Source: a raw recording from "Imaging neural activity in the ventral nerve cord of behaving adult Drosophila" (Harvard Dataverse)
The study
The authors open the dorsal thorax of adult flies to allow two-photon imaging of nerve cord neurons while the animal walks or grooms on a ball.

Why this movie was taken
It is one whole trial of many, collected to learn when Moonwalker Ascending Neurons (MANs), which project from nerve cord to brain, are naturally active. Earlier activation experiments had implicated them in backward walking. Left: x-z cross-section of the neck connective in a tethered female (MAN > GCaMP6s, tdTomato). Cyan is GCaMP6s (calcium), red is tdTomato (activity-independent), white is both. The line labels a dorsal and a ventral pair, but spots are not individually identified and may include other axons; left/right is unrecorded. 0.104 µm/px horizontally; vertical is depth, scale unknown. Right: simultaneous infrared side view; yellow is a computed tint marking movement, and black means no video (it covers 0.8-245.4 s). 300 frames, 0.821 s apart, 0-245.4 s; no air puff detected. Each frame averages two scans, without added motion correction, beside one behaviour snapshot, so steps and walking direction are not resolved. Shifts or changes shared by both colours suggest tissue motion.

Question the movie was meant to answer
Does calcium in the labelled axons change over the trial, in which spots, and is any change related to the fly's movements?

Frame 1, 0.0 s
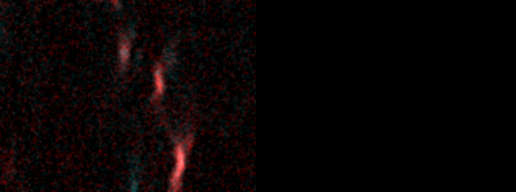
The neck connective carries every axon running between the fly's brain and its ventral nerve cord, and here it is cut optically in cross-section, so each labelled axon appears as a spot stretched along depth, largely by two-photon blur. Moonwalker Ascending Neurons send axons up this tract, probably telling the brain about what the body is doing. When an axon fires, spikes open voltage-gated calcium channels, and calcium binding brightens GCaMP6s within a fraction of a second, then fades over a second or more. tdTomato ignores calcium, so a GCaMP6s rise without a matching tdTomato rise points to activity, whereas a shared change suggests the tissue moved. Artificial activation linked these neurons to backward walking; this trial asks when they are active on their own.

At the start, the labelled axons look mostly quiet. The two strongest profiles, one at middle depth and one at the bottom of the section, are dominated by tdTomato with little GCaMP6s. A third profile near the top has more GCaMP6s relative to tdTomato, and faint GCaMP6s-rich patches lie beside the others, but one frame cannot separate resting calcium or uneven expression from firing. Which profiles are the dorsal and ventral pairs is unknown, and the fly's behaviour is not yet recorded.

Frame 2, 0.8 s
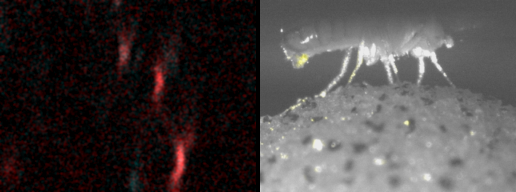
The labelled axons show no calcium rise as the fly first comes into view. The mid-depth and deepest profiles remain dominated by tdTomato, and their positions hold nearly steady, so the connective has barely shifted. The upper profile shows slightly less GCaMP6s than before, but a single step this small could be noise or fading calcium.

The fly stands with several legs reaching the ball. The movement tint marks part of one leg at the abdominal end, the tip of what is probably the abdomen, and scattered marks on the ball. This suggests a small postural adjustment or slight ball rotation, though one snapshot cannot separate that from a step in progress. If the fly is moving this little, it has not visibly recruited these axons. GCaMP6s could miss a few spikes or lag a movement that has just begun, so this quiet state is only a provisional baseline.

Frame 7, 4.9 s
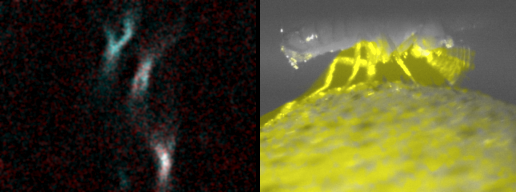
The labelled axons become active, but not at the moment the fly starts moving. By 1.6 s the legs and ball are strongly marked as moving, yet the axons remain mostly dominated by tdTomato. The deepest profile gains GCaMP6s slightly at 2.5 s and clearly by 4.1 s. By 4.9 s the mid-depth profile has followed, and the upper one has become strongly GCaMP6s-rich.

The delay of about two seconds is longer than GCaMP6s usually needs to report strong firing. Spiking probably built up during sustained movement, or began with a particular part of it, rather than with its onset. The front legs are sweeping at 4.9 s, but the snapshots cannot show whether the fly walks, or which way.

The profiles also shift together and change shape, so the connective moved. Motion alone should not raise GCaMP6s relative to tdTomato in the same axon, although the forked upper profile could include a different axon drawn into the section.

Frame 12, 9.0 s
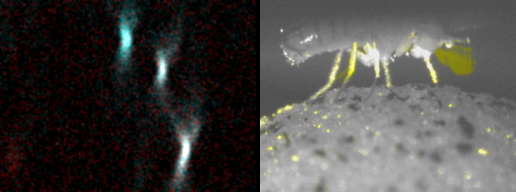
The labelled axons reach their first calcium peak as the bout of movement winds down, then start to lose it when the fly halts. At 5.7 s the mid-depth and deepest profiles still show substantial tdTomato. By 7.4 s, during another strong burst of leg and ball movement, GCaMP6s has risen relative to tdTomato in both, and the upper profile is also brighter. All three peak around 8.2 s, while the ball is slowing but still turning. At 9.0 s the ball has stopped and most legs are planted, with movement marked mainly on the legs and below the head; the axons remain bright, yet each ratio has already slipped by roughly a tenth.

Calcium therefore outlasts the movement without a fresh rise at the halt. Spiking late in the bout followed by slow GCaMP6s decay explains this most simply, although firing that tapers off as the fly stops could add to it.

Less connective motion sharpens both colours, but would not by itself shift their ratio. The mid-depth and deepest profiles briefly double at 6.6 s, so the fork at 4.9 s was probably one axon caught in two positions by averaged scans, rather than an extra axon.

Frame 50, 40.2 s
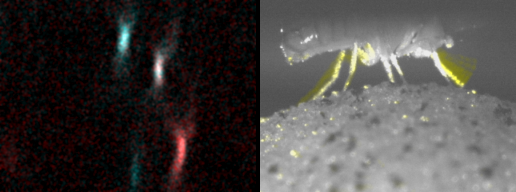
The labelled axons stop acting as a group: within a bout the deepest axon tends to fire early, while the upper and mid-depth axons fire together, later. All three lose calcium through the halt and into the next bout, then rise together at about 14-15 s. The deepest axon then fades and is dominated by tdTomato at 19.7 s, although the legs and ball move strongly and the other two stay bright. Connective motion, which splits or smears the profiles at 14.0 and 29.5 s, could not easily drop the ratio in just one axon, so its firing probably fell.

When the fly stands still from 22 to 25.5 s, all three decline smoothly, the upper pair losing about a third of its ratio in three seconds. That is what slow clearance after firing would look like. As movement resumes, the deepest axon roughly triples its ratio by 28.7 s while the pair is still low; the pair then doubles by 30.4 s. At 37 s the pair rises again without the deepest. Each axon group may therefore track a different phase or kind of movement, rather than its amount.

A faint GCaMP6s profile beside the deepest axon comes and goes; without clear tdTomato, activity and tissue shift are indistinguishable there.

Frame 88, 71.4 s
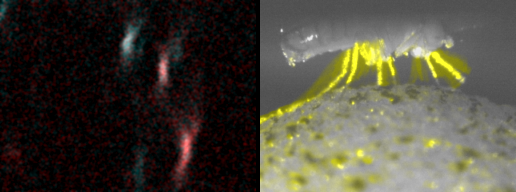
The upper and mid-depth axons now vary together, while the deepest axon follows a different and earlier time course. From 41 to 45 s the fly stands still and GCaMP6s drains from all three. The mid-depth profile doubles at 45.1 s, so the connective shifted even without leg movement, but that alone would not lower the ratio.

Strong leg and ball movement resumes at 46 s, yet the pair stays low for over six seconds. The deepest axon does respond, climbing from about 47.5 s to a peak near 51.7 s. Only then does the pair switch on, more than doubling its ratio between 52.5 and 54.2 s, as the legs and ball move vigorously and the abdomen tip moves too. The deepest axon is fading by then, so the two groups have distinct firing rather than shared tissue motion.

The pair was thus already bright before the front legs lifted and swept at 55.8 s, perhaps in grooming, with the hind legs planted. During that sweeping its calcium falls by about half by 59 s, so front-leg movement does not appear to drive it. A second rise comes at 60.7 s with renewed whole-body movement and lasts to about 64 s; calcium then fades by 66.5 and 71.4 s, though the legs still move. Whole-body movement alone is therefore not enough.

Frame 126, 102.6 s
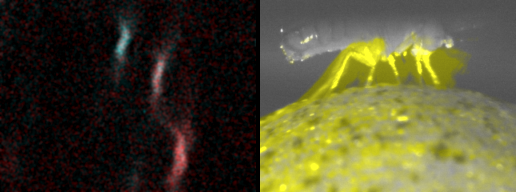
The upper and mid-depth axons switch on together twice, each time some seconds after the fly starts moving, and the deepest gains less. By 76.3 s, with the fly standing still, all three have drained and tdTomato dominates. Movement resumes at 78 s. The deepest axon gains a little by 80 s, while the upper pair stays at its floor; the pair then climbs steeply, its ratio roughly doubling by 82.1 s and reaching about five times the floor by 83.7 s, as one front leg reaches forward and the abdomen tip moves. Both remain GCaMP6s-rich at 87.0 s, when the deepest is moderately raised.

The pair fades from about 89 s, before the movement pauses at 92 s. A short bout at 93.5-95 s brings it back: the rise runs from 94.4 to 96.1 s, ending just as the legs settle. The brightness at 97.7 s, with the legs planted, is the start of a smooth decline through the pause, so it marks calcium left over from that bout rather than firing while standing. At 102.6 s the legs have been moving strongly again for less than two seconds, and the pair has not yet recovered. Movement intensity therefore does not predict calcium, whereas the phase or type of movement might.

Extra GCaMP6s profiles near the upper axon at 87.0 s may be active neighbours, tissue shifted into view, or the same axon caught in two positions.

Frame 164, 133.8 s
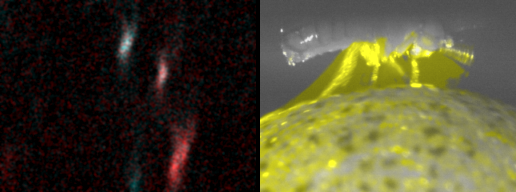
The upper and mid-depth axons fire together in three more episodes, and the deepest axon joins only the first two. As the bout that began at 101 s continues, all three brighten by 104.3 s, then drain while the fly stands from 106 to 111 s. When movement resumes at 111.6 s, the deepest axon rises a little ahead of the pair, which peaks at 114.1-114.9 s. The front legs then sweep off the ball with the hind legs planted, at 118.2 s and around it, and the pair's calcium falls steadily, so this movement does not drive it.

The third episode is stronger and belongs to the pair alone. About 2.5 s after the legs and ball start moving again, GCaMP6s jumps in both axons by 123.9 s, with a peak at 127.2 s. It is already falling at 128.9 s and lower still at 133.8 s, despite continued leg and ball movement. The connective shifts and profiles double at 123.9 s, but that cannot explain why two axons gain GCaMP6s relative to tdTomato and the deepest does not. Shared input to the upper two therefore looks more likely.

The GCaMP6s-rich profile beside the deepest axon brightens at 126-128 s, two seconds after the pair, and persists at 133.8 s; it may be another active axon with its own timing, though tissue shift remains possible.

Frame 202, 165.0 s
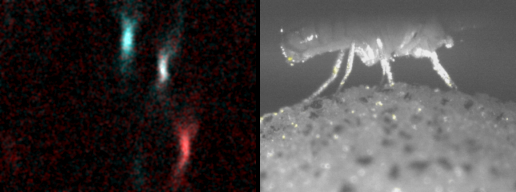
The upper and mid-depth axons fire together in several separate bursts, each during a movement bout, while the deepest axon does something of its own. At 137-138.7 s, with the fly standing still and the upper pair low, GCaMP6s roughly doubles in the deepest axon relative to tdTomato. The gain is small, but it comes without leg movement and with the profile steady, so it is hard to blame on tissue motion.

The pair switches on about three seconds after legs and ball start moving, between 142 and 143.6 s, and is still bright at 144.4 s. It dims during a pause, is restored at 150-151 s by a second bout, and dims again through another pause at 152-153.5 s, so it is low at 154.3 s, when movement has only just resumed. By 156 s it is bright again, and it peaks around 159 s. The waxing and waning thus follows separate bouts rather than one continuous one, strengthening the case for shared input. A last rise comes at 163.4 s as the bout ends, so the brightness at 165.0 s, with the fly still, is probably slowly decaying GCaMP6s.

The faint GCaMP6s profile beside the deepest axon doubles with the others at 149.4 s, so it is probably a real neighbouring axon. It stays bright from about 145 to 152 s, including a pause in which the pair fades.

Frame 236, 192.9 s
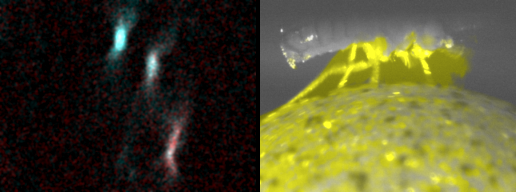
The upper and mid-depth axons repeat their shared on-off pattern, and the deepest axon finally joins them. From 165 to 172 s the fly holds one stance over an unmoved ball while calcium in both upper axons drains smoothly, halving in about three seconds, so that by 169.9 s little GCaMP6s is left. The brightness at that halt was therefore temporary, as expected from slow clearance after the bout rather than a sustained signal of standing.

At 174.0 s the legs move and ball spots streak with rapid rotation, but all three axons stay low, because the bout has only just begun. The pair switches on abruptly at 175.6 s, about two and a half seconds into it, and holds through 178.9 s. It drains again as the fly stands at 180-184 s, then brightens at 187-189 s, again about three seconds after movement resumes. Activity thus comes within active periods, some seconds after they start, without following movement moment by moment.

By 192.9 s the deepest axon also gains GCaMP6s relative to tdTomato, having crept up since about 186 s. Its GCaMP6s-rich neighbour peaks at 178.9 s, when the deepest axon is low and the pair is merely steady, so it probably fires separately.

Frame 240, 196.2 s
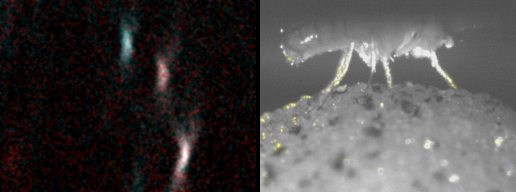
The upper and mid-depth axons begin to lose calcium as the fly stops, and here the sequence is caught closely enough to follow. Both stay GCaMP6s-rich while the legs and ball move strongly through 194.5 s. They dim at 195.3 s as the ball slows, and by 196.2 s, with the legs planted and the ball almost still, tdTomato dominates the mid-depth axon and the upper one is fainter but still GCaMP6s-rich. The mid-depth ratio has lost about 40% since 193.7 s, yet remains well above its quiet level. A fall over two seconds fits firing that dropped near the end of the bout, followed by indicator decay. No burst at the halt is visible, which favors slow decay over stop-related firing for similar pauses.

The deepest axon behaves differently. Its calcium is clearest at 193.7 s, after the pair has already been bright for several seconds, and it persists almost undiminished at the halt, so this axon again keeps its own time course. The connective shifts at 193.7 s, doubling the upper two profiles, but a shift shared by all would not make one axon hold its ratio while the others lose theirs.

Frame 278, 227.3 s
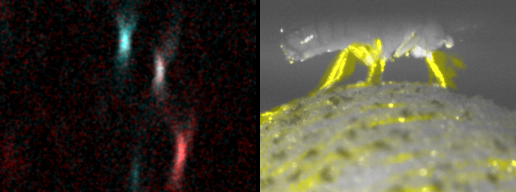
The deepest axon and the upper pair now respond to different bouts, clearly separating their firing. From 197 to 201 s the fly moves vigorously, yet the upper and mid-depth axons keep losing calcium, while the deepest stays raised until about 200 s. All three drain as the fly stands, and tdTomato dominates by 206.8 s. In a brief bout at 207.7-209.4 s the deepest axon alone brightens, roughly tripling its ratio, and the pair stays near its floor. The front legs then sweep beside the head until about 212 s, probably head grooming, with the other legs planted and the ball still. The pair stays low and the deepest fades, even though the connective shifts enough to double their profiles, so neither front-leg movement nor tissue motion alone raises the ratio.

The next bout, at 213.5-215.8 s, does the reverse: the pair triples its ratio by 215.8 s, as the abdomen tip also moves, and the deepest hardly changes. The pair's brightness at 216.7 s, with the fly standing again, is what remains of that burst; it halves within about three seconds. It is low at 222.4 s early in the following bout, leaps by 223.2-224.1 s, and has already partly fallen by 227.3 s.

The deepest axon's neighbor reappears at 216.7 s while that axon stays low, again suggesting separate firing; it may share some of the upper pair's input.

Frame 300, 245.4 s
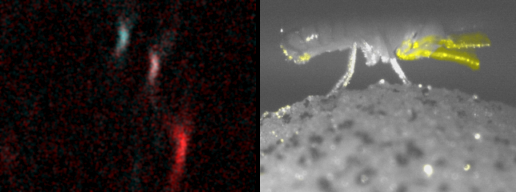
The upper and mid-depth axons run through two more shared on-off cycles, then fade as the fly shifts from whole-body movement to its front legs. Both rise to a peak at about 229-230 s during vigorous movement and dim smoothly once the fly stands, from about 232 s. At 236.4 s the legs and ball move strongly again, yet GCaMP6s is low. Connective motion splits the profiles then, but would not by itself lower the ratio. The deepest axon gains slightly first, by 237-238 s, and only then does the pair jump, between 238.0 and 239.7 s, so firing again comes some seconds after movement resumes.

From 240.5 to 245.4 s the front legs reach and sweep ahead of the head, probably rubbing, with the other visible legs planted and the ball still. The pair's calcium falls by about half, as expected if grooming does not drive it.

The deepest axon stays mostly dominated by tdTomato and ends at its floor. Its neighbor is visible at 230.6 s, lost at 236.4 s and faintly back at 239.7 s; here it roughly follows the upper pair, though too weakly to establish shared input. Across the trial, the pair's calcium rises within whole-body movement bouts and drains after them, but which action drives it remains unresolved.

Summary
Labelled axons in the neck connective, probably including Moonwalker Ascending Neurons, carry signals from nerve cord to brain. Their spiking admits calcium, which brightens GCaMP6s but not tdTomato. At 0-0.8 s three main profiles were quiet. All three gained GCaMP6s relative to tdTomato during the first strong movement bout, peaked at about 8 s and began to fall as the fly settled.

Thereafter the upper and mid-depth axons rose and fell almost as one (correlation of their ratios about 0.97), while the deepest went its own way (about 0.4). The pair switched on abruptly some twenty times, within one or two seconds, during or at the edge of movement bouts, as at 54, 83, 124, 143, 156, 176, 188, 215, 224 and 239 s. It then drained smoothly, halving in about three seconds whenever the fly stood or moved only its front legs. The deepest axon often rose sooner after movement began (27-28, 48-52, 208-209 s), and once, weakly, while the fly stood (137-138 s). All three were low or falling at the end, as the front legs swept.

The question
Largely yes. Calcium clearly changes in all three main profiles: compare 0.0 with 8.2 s. GCaMP6s rises relative to tdTomato, and axons change independently, so connective motion alone cannot explain it.

The pair's calcium is related to movement with a delay: it matches ball movement best about 2.5 s later, partly because GCaMP6s clears slowly. The switch-on itself commonly comes 2.5-4 s into a bout, so frames from early in a bout (174.0, 236.4 s) are dark despite strong movement. Bright pauses (97.7, 165.0, 216.7 s) follow bouts and decay without new rises, so they are mainly leftover signal. Movement is not sufficient: the pair stayed low from 46 to 52 s, at 197-201 s and at 207.7-209.4 s. The deepest axon also follows movement, less strongly and with a shorter lag. Walking direction, backward walking and axon identity remain unresolved.

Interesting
1. The upper and mid-depth axons act as one unit and the deepest does not, most clearly at 207.7-215.8 s, when each responds to a different bout. The pair may be two matching neurons with shared input, and the deepest another type. I am confident of the pattern, which recurs in two other trials of this fly, but not its cause. Tracing each axon to its cell body would test it.

2. The pair's rises coincide with movement of the abdomen tip: among moving frames, more abdomen movement goes with a steeper rise (correlation about 0.6), but not in the deepest axon (about 0.1). Two other trials of this fly agree. The axons may report a particular forceful act, such as pushing at the ball, rather than stepping in general. In later work on these neurons, pushing and backward walking were encoded prominently and forward walking more weakly (PMC10076225). Abdomen movement alone does not suffice (116-117 s). Confidence is moderate for the association and low for the act. Leg tracking and signed ball rotation, fitted with a GCaMP6s decay model, would decide.

3. Front-leg sweeping with the other legs planted goes with low or falling calcium in the pair every time (55.8-59, 116-120, 210-212 and 240.5-245.4 s); at 55.8 s it was already bright from the preceding bout. The pair probably favours whole-body movement over grooming. Confidence is moderate; dust-evoked grooming compared with walking in the same fly would test it.

